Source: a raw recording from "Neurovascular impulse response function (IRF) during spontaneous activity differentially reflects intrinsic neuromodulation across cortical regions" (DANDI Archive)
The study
The authors use widefield imaging through cranial windows in awake, head-fixed mice to follow spontaneous cortical activity, neuromodulator release and blood signals together, while tracking arousal by pupil size, whisking and body movement.

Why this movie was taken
It is one of many resting-state recordings, collected to relate neuronal activity to haemodynamics in different internal states; this excerpt was not chosen for its content. Female Thy1-jRGECO1a mouse, both hemispheres, anterior up (possibly rotated or mirrored), no stimulus. Left: jRGECO1a, population neuronal calcium. Middle: GRAB-ACh, acetylcholine. Right: total haemoglobin, brighter when blood volume rises. Grey is change from each pixel's clip median: calcium -4.9 to +6.8% dF/F, GRAB -3.0 to +4.3% dF/F, haemoglobin -3.3 to +2.8 uM. The clip covers 0-54 s, 0.3 s per frame; in the middle and right panels every other frame is interpolated. Fluorescence is corrected for haemoglobin absorption, but vessel artefacts can remain; motion and bleaching are uncorrected. Single cells are not resolved; no spatial scale. Pupil (% of eye diameter, median 27): 18-23 until 22 s, 29-30 at 22-28 s, 20-25 until 38 s, then 26-34. Body movement was highest at 2-4, 12-14, 20-22 and 38-40 s.

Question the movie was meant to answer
How do spontaneous calcium, acetylcholine and blood volume vary across the cortex, and does their relation depend on arousal?

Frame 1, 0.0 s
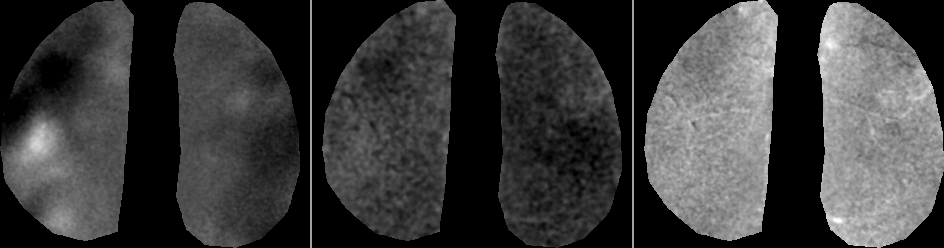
The dorsal cortex of an awake mouse is being filmed at the level of neuronal populations. Thy1-driven jRGECO1a reports calcium, mainly in pyramidal neurons, so it follows their summed spiking and dendritic activity. GRAB-ACh senses acetylcholine, released in cortex largely by basal forebrain axons whose firing generally rises with arousal and movement. Total haemoglobin follows blood volume: in other work, active neurons and their partner cells dilate arterioles, and blood volume rises about a second later, while neuromodulators can also act on vessel tone. With no stimulus, the experiment asks how these three signals vary together as internal state shifts.

The mouse starts in a probably low-arousal state, with its pupil (22%) below the recording median of 27% and little whisking. Acetylcholine is correspondingly below its median over most of both hemispheres, lowest in the lateral cortex of one. Calcium is instead local and asymmetric: in the opposite hemisphere, a lateral population, probably somatosensory, is strongly active, while the cortex just anterior to it is well below its median. That pairing could be neighbouring areas in different phases of a slow fluctuation or a travelling wave; one frame cannot tell. Blood volume is near or slightly above median and fairly even, with no matching patch, perhaps because the vascular response lags.

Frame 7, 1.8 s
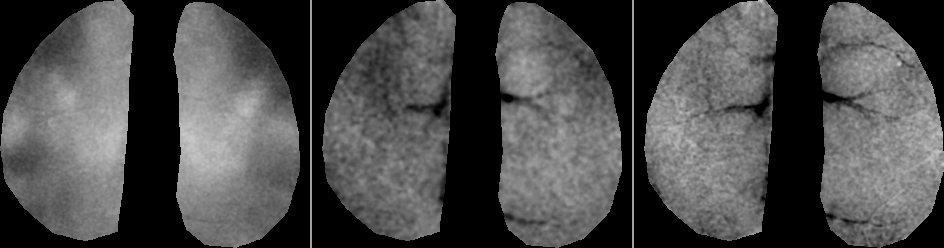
Pyramidal populations swing between active and quiet within a few tenths of a second while acetylcholine climbs, just before or at the onset of the 2-4 s movement. One hemisphere's anterolateral cortex falls quiet, partly recovers, drops deepest at 0.9 s, then recovers again, which looks more like recurring local down-phases than one travelling wave. At 1.5 s both lateral, probably somatosensory, areas burst together, then subside within 0.3 s as calcium becomes broadly elevated along medial cortex. Matching bursts suggest callosal or shared thalamic drive.

GRAB-ACh climbs from its low starting level through 1.2 s in both hemispheres, then mainly in one by 1.8 s, as expected if basal forebrain axons are being recruited. Blood volume edges up until 1.2 s, then drops abruptly by about 1 uM by 1.8 s in parenchyma as well as in large vessels near the midline. So sudden a fall is faster than arteriole constriction usually is, so brain motion or a pressure change is likelier; the same vessels darken in the GRAB panel, so those lines are not acetylcholine changes. Any dilation from the calcium burst may still be too early to see.

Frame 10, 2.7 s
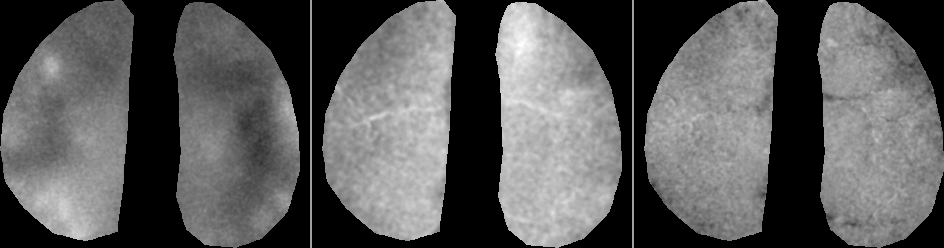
Acetylcholine keeps rising as movement begins, but pyramidal populations still swing between active and quiet phases, so rising cholinergic drive has not yet abolished the slow local cycling. By 2.1 s lateral, probably somatosensory, cortex has gone quiet in both hemispheres, while medial cortex and paired anterolateral foci stay active. Posterolateral foci then appear on both sides and grow by 2.4 s into a strong burst across one hemisphere's posterior, probably visual, cortex. By 2.7 s calcium has dropped widely. In the opposite hemisphere the trough has deepened and shifted medially as the lateral edge recovers, which fits a travelling down-phase, though staggered local recovery could look similar.

GRAB-ACh brightens broadly, most in one anteromedial region, where it is about twice as high as elsewhere by 2.4 s, consistent with widespread basal forebrain release that is regionally uneven. Parenchymal blood volume returns to near or just above its median, with no patch matching the bursts. Large vessels reverse from dark to bright in both GRAB and haemoglobin within 0.6 s, making brain motion likelier than constriction.

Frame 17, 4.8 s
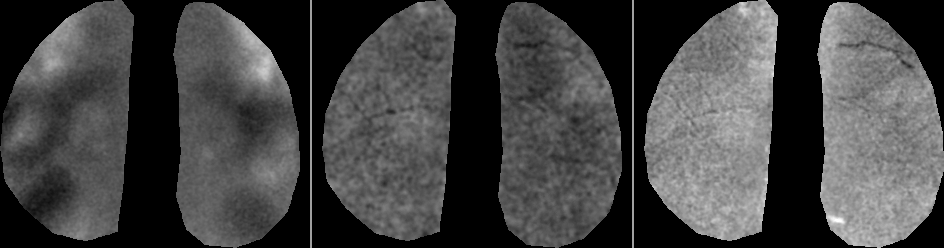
The acetylcholine transient ends as the movement bout eases: GRAB-ACh peaks near 3.0 s in both hemispheres, fades from 3.6 s, and by 4.8 s is below its median. The anteromedial region that was brightest is now among the darkest, so local release or clearance probably swings more there. Because the pupil stays small, this looks like a brief cholinergic pulse without a lasting arousal shift.

Pyramidal populations keep cycling. Posterolateral cortex is active on both sides by 3.3 s, then one hemisphere's central, possibly sensorimotor, cortex bursts at 3.6 s. By 4.2 s a deep trough covers cortex just anterolateral to that burst, and by 4.8 s paired anterolateral foci are active while lateral and posterolateral cortex is quiet.

Parenchymal blood volume rises broadly to a peak at 3.6 s, then falls back close to its median by 4.8 s. Delayed dilation after the bursts could contribute, but the rise matches no single calcium patch and lasts only about a second. Abrupt vessel reversals indicate motion. Vessels keep the same sign in GRAB and haemoglobin, as over-correction would produce, so the falling blood signal could exaggerate the GRAB fall.

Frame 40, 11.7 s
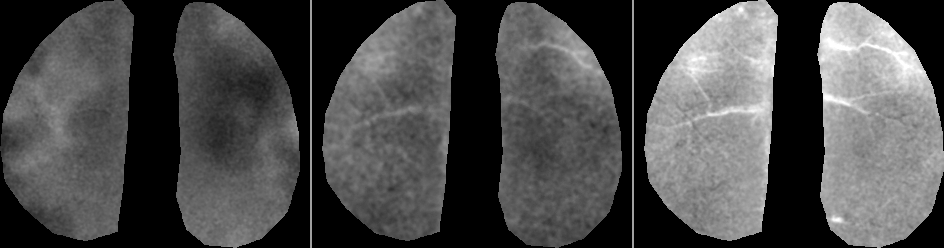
In this quiet spell between movements, the cortex settles deeper into its low-arousal pattern: acetylcholine falls to a broad minimum at 9.0 s with the pupil still small, as expected if basal forebrain drive wanes. Paired anterolateral populations, perhaps orofacial sensorimotor cortex, fire repeated bursts, near 5.4, 7.5, 8.4-9.0 and, across a wider area, 10.5 s, with troughs between them. By 11.7 s these bursts have ended and a deep trough covers much of one hemisphere, consistent with a down-phase.

GRAB-ACh stays raised at the same paired foci while the surrounding cortex darkens, and does so even between bursts, when local calcium is below its median. Local release could do this, but the patch follows local blood volume more closely than calcium, so haemoglobin correction error is likelier than jRGECO1a crosstalk, which is small in a similar imaging system (3-9% of the signal, PMC11177117).

Blood volume now shows its first clear match to calcium: both anterolateral regions brighten by 9.6 s, about a second after the 8.4-9.0 s bursts, and remain raised at 11.7 s, as delayed neurovascular dilation predicts. Large vessels brighten abruptly at 6.0 s and stay bright, so real filling may add to motion. GRAB-ACh rises briefly above its median at 11.4 s and is falling again by 11.7 s.

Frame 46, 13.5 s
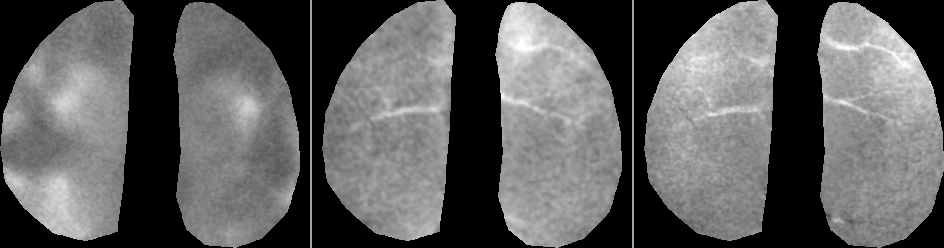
Movement again recruits a broad acetylcholine pulse and briefly shifts the cortex from patchy cycling to widespread activation. GRAB-ACh dips at 12.0 s, then climbs in both hemispheres through 13.5 s, most in the same anteromedial region as in the first bout. Repeated release there could reflect dense or strongly recruited basal forebrain input. Calcium shows no matching anteromedial peak, so crosstalk alone cannot explain the focus.

In one hemisphere, pyramidal activity appears laterally, then bursts anterolaterally at 12.6 s beside a deep trough. By 12.9 s medial cortex is active on both sides, perhaps movement-related drive, and it subsides by 13.2 s. Paired, probably sensorimotor, foci return at 13.5 s, so synchronised local activity persists while the pupil stays small.

Blood volume eases modestly from 12.6 s despite these bursts, though the anterolateral regions stay relatively full. Fading dilation, noradrenergic constriction or a delay could explain this. Vessels change with the same sign in GRAB and haemoglobin, so a falling blood signal would tend to hide a GRAB rise rather than create it, which strengthens the reading of real release.

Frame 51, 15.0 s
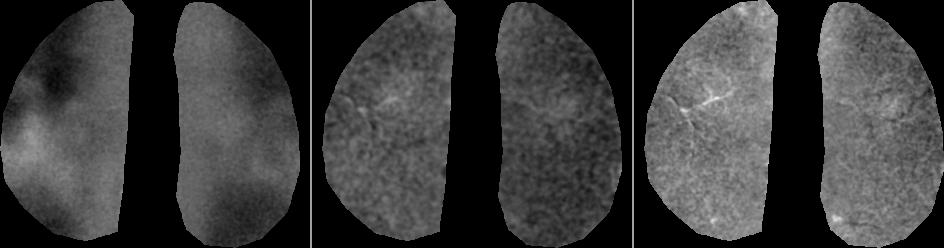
The acetylcholine pulse collapses as the movement bout ends, and pyramidal populations go from a wide burst into a paired quiet phase. GRAB-ACh peaks near 13.8 s, fades through 14.4 s and is broadly below its median by 15.0 s, lowest in the hemisphere whose anteromedial cortex had been brightest. As after the first bout, the pupil stays small, so the cholinergic drive is probably phasic.

The paired, probably sensorimotor, foci intensify at 13.8 s, and by 14.1 s calcium is high across most of one hemisphere. It subsides over the next 0.6 s, and by 15.0 s anterolateral and posterolateral cortex is deeply quiet on both sides, leaving one lateral patch relatively active. Such bilateral silence after a burst fits a shared down-phase, perhaps from withdrawn thalamic or callosal drive.

Blood volume keeps falling and reaches a low at 15.0 s. Cortex around both former foci loses less than its hemisphere, leaving faint relative brightening about a second after the calcium peak, which weakly supports delayed neurovascular dilation. Weak GRAB-ACh remnants there could be residual haemoglobin correction error rather than release.

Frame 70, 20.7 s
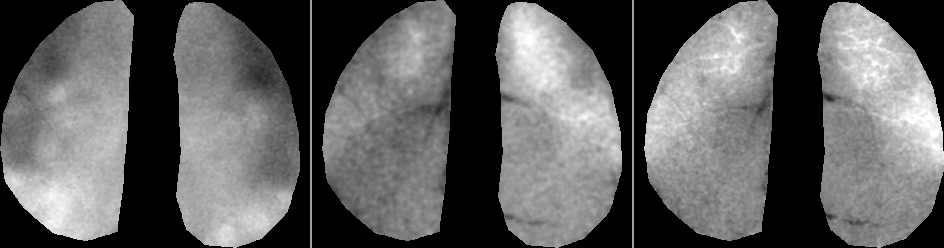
A third movement bout ends another low-acetylcholine spell, as lateral bursts give way to broad medial and posterior activation. GRAB-ACh is very low at 15.9 s while paired anterior populations are active; activity then shifts to paired lateral, probably somatosensory, cortex at 16.8 s. Those areas burst strongly together at 18.9 s, and one remains intensely active at 19.8 s. By 20.7 s both have quietened, while medial and posterior, probably visual, cortex is active on both sides, perhaps through movement-related drive.

Blood volume gives its clearest match yet: lateral cortex fills by 19.8 s and more by 20.7 s, most in the hemisphere with the prolonged burst, as delayed neurovascular dilation predicts. The newly active posterior cortex has not filled.

GRAB-ACh again surges anteromedially, in the hemisphere favoured before, fitting movement-linked basal forebrain release. However, anterior and lateral blood volume now rises too, so imperfect correction may shape this pattern. Dark vessels near the midline probably reflect motion.

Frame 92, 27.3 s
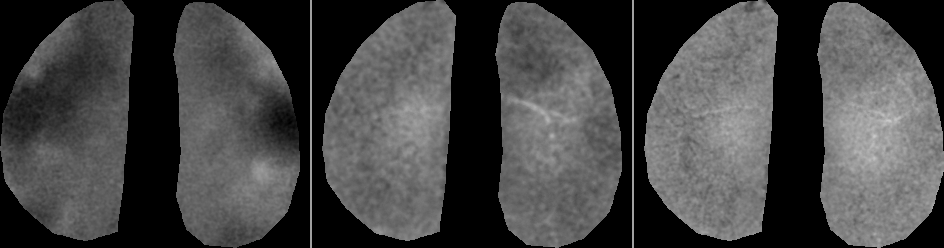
The third movement bout leads into a longer arousal episode. GRAB-ACh spreads from its anteromedial peak over both hemispheres by 21.6 s, fades, surges again at 24.0 s, and returns near its median by 27.3 s. Body movement stays above twice its recording median until 26 s, and whisking picks up again at 24-26 s, so the long cholinergic episode fits repeated recruitment of basal forebrain axons by continuing movement. The pupil is dilated throughout and is still dilated when acetylcholine has gone, as expected of a slower readout of arousal.

Pyramidal activity leaves posterior cortex for paired medial-central foci, probably limb or trunk sensorimotor cortex. They burst at 21.3-21.6 s, the strongest calcium so far, and recur near 23.7 and 25.5 s, then fade. Strong lateral bursts are absent, but deep anterolateral and lateral troughs persist, so synchronised local down-phases may continue despite greater arousal.

Lateral blood filling subsides as medial-central cortex fills strongly by 22.2 s, less than a second after its burst. Blood volume drops broadly at 25.2 s, but a diffuse medial-central patch outlasts the calcium foci at 27.3 s. This supports slow, delayed neurovascular dilation. GRAB-ACh is faintly raised over the same patch, so haemoglobin correction error may contribute there; bright vessel branches are not acetylcholine release.

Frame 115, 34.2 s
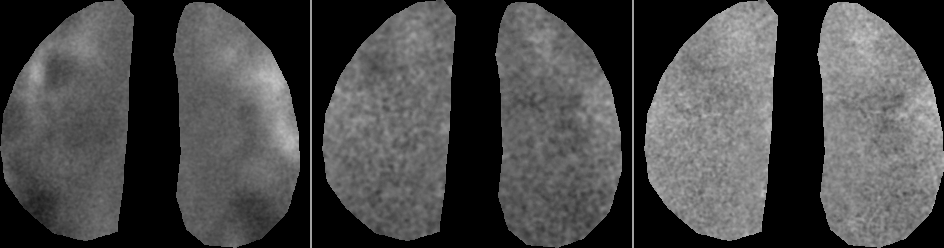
The cortex slips back into its low-arousal mode as the pupil constricts again after 28 s: cholinergic tone falls and pyramidal bursting returns to anterior and lateral cortex. A moderate movement bout at 28-30 s brings only a small, brief GRAB-ACh rise near 29.4 s, so movement does not recruit basal forebrain axons equally each time. GRAB-ACh is below its median over much of both hemispheres by 30.6 s and lowest at 33.0 s, most in one hemisphere, with short partial rises at 31.8 and 33.6 s, the latter mainly anteromedial.

One hemisphere's anterolateral trough gives way to paired anterolateral foci at 27.6 s and an anterior burst by 28.5 s. Paired lateral, probably somatosensory, populations are active at 29.7 s and strongly at 33.0 s, while posterior, probably visual, cortex falls quiet on both sides. By 34.2 s activity has shifted anterolaterally along both lateral edges and the posterior troughs are shallower.

The medial-central blood patch fades by 30.6 s, as expected once its neurons quieten. Blood volume then fluctuates broadly and ends close to its median, without clear filling matched to the lateral bursts, so local coupling looks weaker here than around 20 s. GRAB-ACh partly follows these swings, leaving shared haemoglobin or motion error possible.

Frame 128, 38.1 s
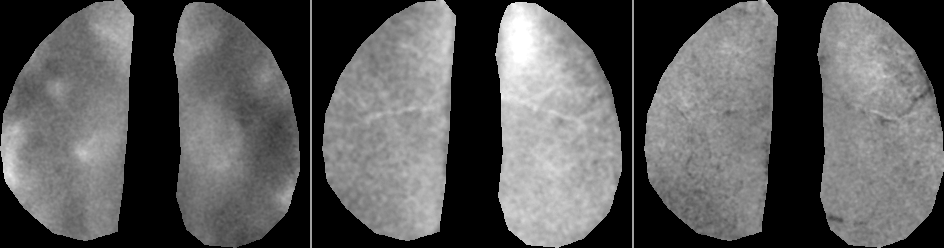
The cortex sinks into another low-acetylcholine state, then switches abruptly toward arousal as movement builds. GRAB-ACh falls to a minimum near 36.0 s, not quite as deep as at 9.0 s, while strong bursts sweep lateral and anterolateral, probably somatosensory, cortex on both sides. Deep neighbouring troughs fit synchronised down-phases under weak basal forebrain drive.

After a partial rise at 36.6 s and a further dip at 37.2 s, pyramidal activity shifts at 37.5 s to paired medial-central cortex as lateral cortex quietens, and by 37.8-38.1 s acetylcholine surges across both hemispheres, first and strongest in the same anteromedial region. The rise begins before the 38-40 s movement peak, but movement is already above its median at 36-38 s, so it could accompany early movement, preparation or the arousal change. In other work, cholinergic axons also become active before walking starts, probably because whisking and arousal rise first (PMC10238096).

Blood volume fills one anterolateral region by 36.6 s, about half a second after its 36.0 s burst, and stays raised at 36.9 s, supporting delayed neurovascular dilation, then drifts back to its median by 38.1 s. This fall is small beside the GRAB rise and does not explain its anteromedial peak.

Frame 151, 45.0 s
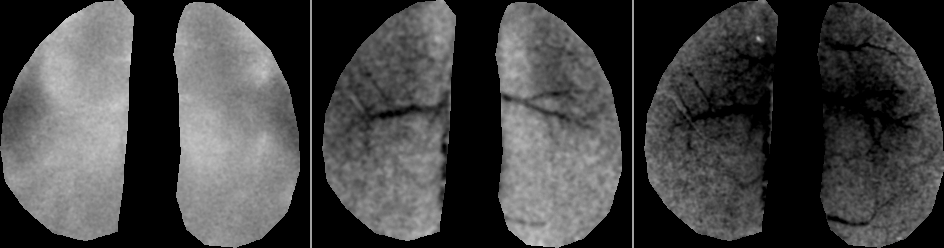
Movement and arousal now bring widespread neuronal activity with repeated acetylcholine pulses, and blood volume twice drops suddenly. At 39.0 s, in the movement peak, GRAB-ACh reaches as high a peak as at 21.6 s. At 39.3 s pyramidal activity is high across medial and posterior cortex. It collapses by 40.5 s into a deep anterolateral trough in one hemisphere, and anterolateral populations are active on both sides at 42.6 s. By 45.0 s calcium is broadly raised, with paired lateral troughs, probably in somatosensory cortex.

Acetylcholine rebounds at 40.8 s, mainly in one hemisphere, fades by 41.4 s and surges again in both by 43.8 s. Body movement is then only about twice its median but whisking is strong at 42-44 s, so facial movement may accompany this pulse. The pupil is now dilated.

Blood volume falls at 39.0 s, recovers by 39.6 s, and posterior vessels then fill to a maximum near 41.4 s, one to two seconds after posterior activation, fitting delayed dilation. It drops to its lowest so far at 45.0 s, in parenchyma as well as vessels, with most of the fall in the last 0.6 s. That is faster than arteriole constriction usually is, so motion or a pressure change is likelier, though slower constriction may underlie the earlier decline. Vessel-shaped GRAB-ACh darkening and the anterior dimming around it probably include correction error.

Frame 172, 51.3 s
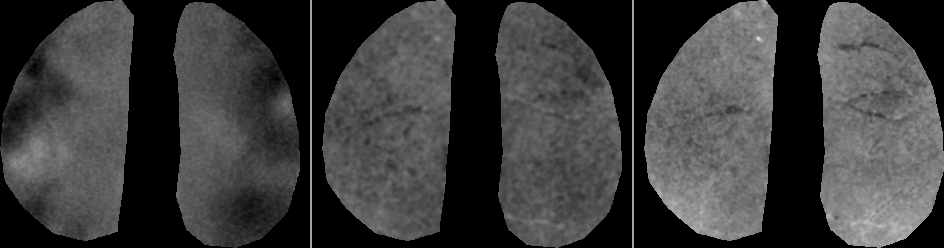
The broad blood loss proves to be a blip, while pyramidal populations return to patchy cycling despite the dilated pupil. Parenchymal blood volume is back near its median by 45.6 s, within 0.6 s of its low, then fluctuates just below it. Constriction and re-dilation of arterioles could hardly be that fast, so brain motion or a brief pressure change is likelier than noradrenergic constriction.

The fading of GRAB-ACh after 45.0 s is consistent with a waning cholinergic pulse. It rises again at 49.2-50.4 s, peaking at 49.8 s and most in the familiar anteromedial region, during a moderate movement bout at 48-50 s, then subsides. At 49.8 s blood volume also drops sharply across the cortex and recovers by 50.4 s, so this pulse again coincides with probable motion.

Calcium passes through shifting lateral foci to a paired medial-central and strong posterolateral, probably visual, burst at 48.9-49.2 s, followed by broad activation at 49.8 s. By 51.3 s deep lateral troughs flank one active patch, so down-phase-like silence is not confined to small-pupil periods. Posterior blood volume rises by 50.4 s and stays above the rest of that hemisphere in at least one hemisphere, fitting delayed neurovascular dilation after that burst.

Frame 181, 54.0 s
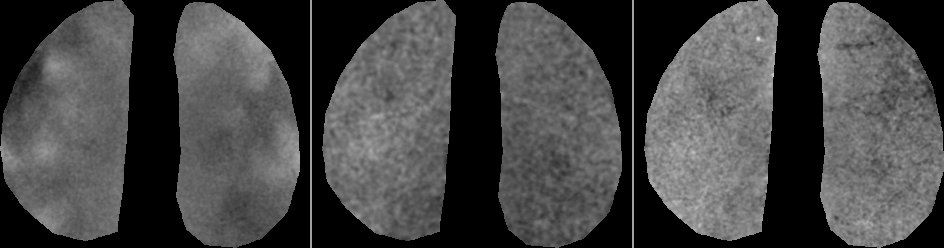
Pyramidal populations make one more switch from lateral to medial-posterior activity, and acetylcholine partly rebounds alongside it. Paired lateral, probably somatosensory, foci are active at 51.6 s and stay patchy through 52.8 s. By 53.1 s calcium is moderately raised along medial cortex on both sides and in parts of posterior cortex while lateral cortex is quiet; it subsides within 0.3 s, and weaker lateral foci return by 54.0 s.

GRAB-ACh sinks widely to its second-lowest level of the clip at 52.8 s, as the pupil has eased back to near its recording median, then rises modestly, mainly in the familiar anteromedial region, by 53.4 s, with body movement a little under twice its median. That focus is gone by 54.0 s, while the opposite hemisphere is near or slightly above its median. This fits brief, uneven basal forebrain release, but interpolation blurs whether it led the calcium burst.

Posterior blood volume eases as its earlier burst recedes, and medial cortex has not visibly filled by 54.0 s, perhaps because dilation lags. One anterolateral dark patch appears in both GRAB and haemoglobin, so it is probably correction error. Across the clip, acetylcholine follows movement and whisking more closely than pupil size at the same moment.

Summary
In awake mouse cortex, pyramidal populations fluctuate locally, basal forebrain axons probably release acetylcholine more broadly, and blood volume follows both neuronal demand and wider influences. During small-pupil periods, mainly before 22 s and at 28-38 s, paired anterolateral and lateral populations burst beside deep troughs (8.4-9.0, 18.9, 33.0 s), while acetylcholine fell to minima near 9, 16 and 36 s; it also fell at 52.8 s with the pupil near its median. Around movement, acetylcholine surged (peaks 3.0, 13.8, 21.6, 39.0 s) and calcium often shifted to medial or posterior cortex. The first two pulses were brief; the third, with a second surge at 24.0 s, lasted until about 25 s while movement continued and the pupil was dilated. Further surges at 40.8, 43.8 and 49.8 s came with weaker movement or whisking, and patchy calcium persisted. Blood volume sometimes filled active regions about a second later (9.6, 19.8-21.0, 22.2 s), but also dropped suddenly everywhere at 1.8, 39.0, 45.0 and 49.8 s, recovering within about 0.6 s.

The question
Partly. Calcium is regional and often bilateral, acetylcholine broad with an anteromedial peak, and blood volume slow with occasional local matches. In 2 s averages acetylcholine follows whisking (r 0.78) and body movement (0.71) better than simultaneous pupil size (0.36); it matches the pupil 2 s later better (0.64), as expected if the pupil lags. A movement bout at 28-30 s nevertheless brought little acetylcholine. After removing whole-cortex changes, local calcium and blood volume correlate best at 0.6-1.2 s lag, equally below (0.45) and above (0.44) the pupil median, so this clip shows no arousal dependence of local coupling. Matches still varied: at 33.0 s lateral bursts lacked clear filling. This is one animal with few state changes. Vessels share sign in GRAB and haemoglobin throughout, suggesting motion or over-correction: local GRAB patches over filled cortex (10.5, 20.7 s) are doubtful, whereas falling blood would not create the 13.8 and 38-39 s surges.

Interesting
1. One hemisphere's anteromedial cortex repeatedly led and showed the largest acetylcholine swings (2.4, 13.8, 20.4-21.0, 37.8 s), about 1.6 times its counterpart's. The same region varied most in another recording of this mouse. It may receive denser or more strongly recruited cholinergic input, but uneven sensor expression or optics could explain it. Confident of the pattern, unsure of the cause. Map sensor expression, image an acetylcholine-insensitive GRAB mutant, and record local cholinergic axons.

2. Calcium often switched from lateral to medial-posterior cortex as acetylcholine rose (20.7, 37.5-38.1, 48.9-49.8 s); across the clip the medial-posterior minus lateral difference correlates with acetylcholine (r 0.61, near zero lag). Arousal may favour one network, or movement may drive both changes. Moderately sure; only a few events. Align many recordings to switches with and without movement, then silence basal forebrain cholinergic neurons.

3. Blood volume dropped across the cortex within 0.6 s, near movement or acetylcholine surges (1.8, 39.0, 45.0, 49.8 s), and as quickly recovered. That is probably too fast for noradrenergic constriction; motion or pressure changes are likelier. Similar abrupt falls occur in other recordings of the dataset. Track motion, arteriole diameter and blood pressure, image noradrenaline, and test adrenergic blockade.

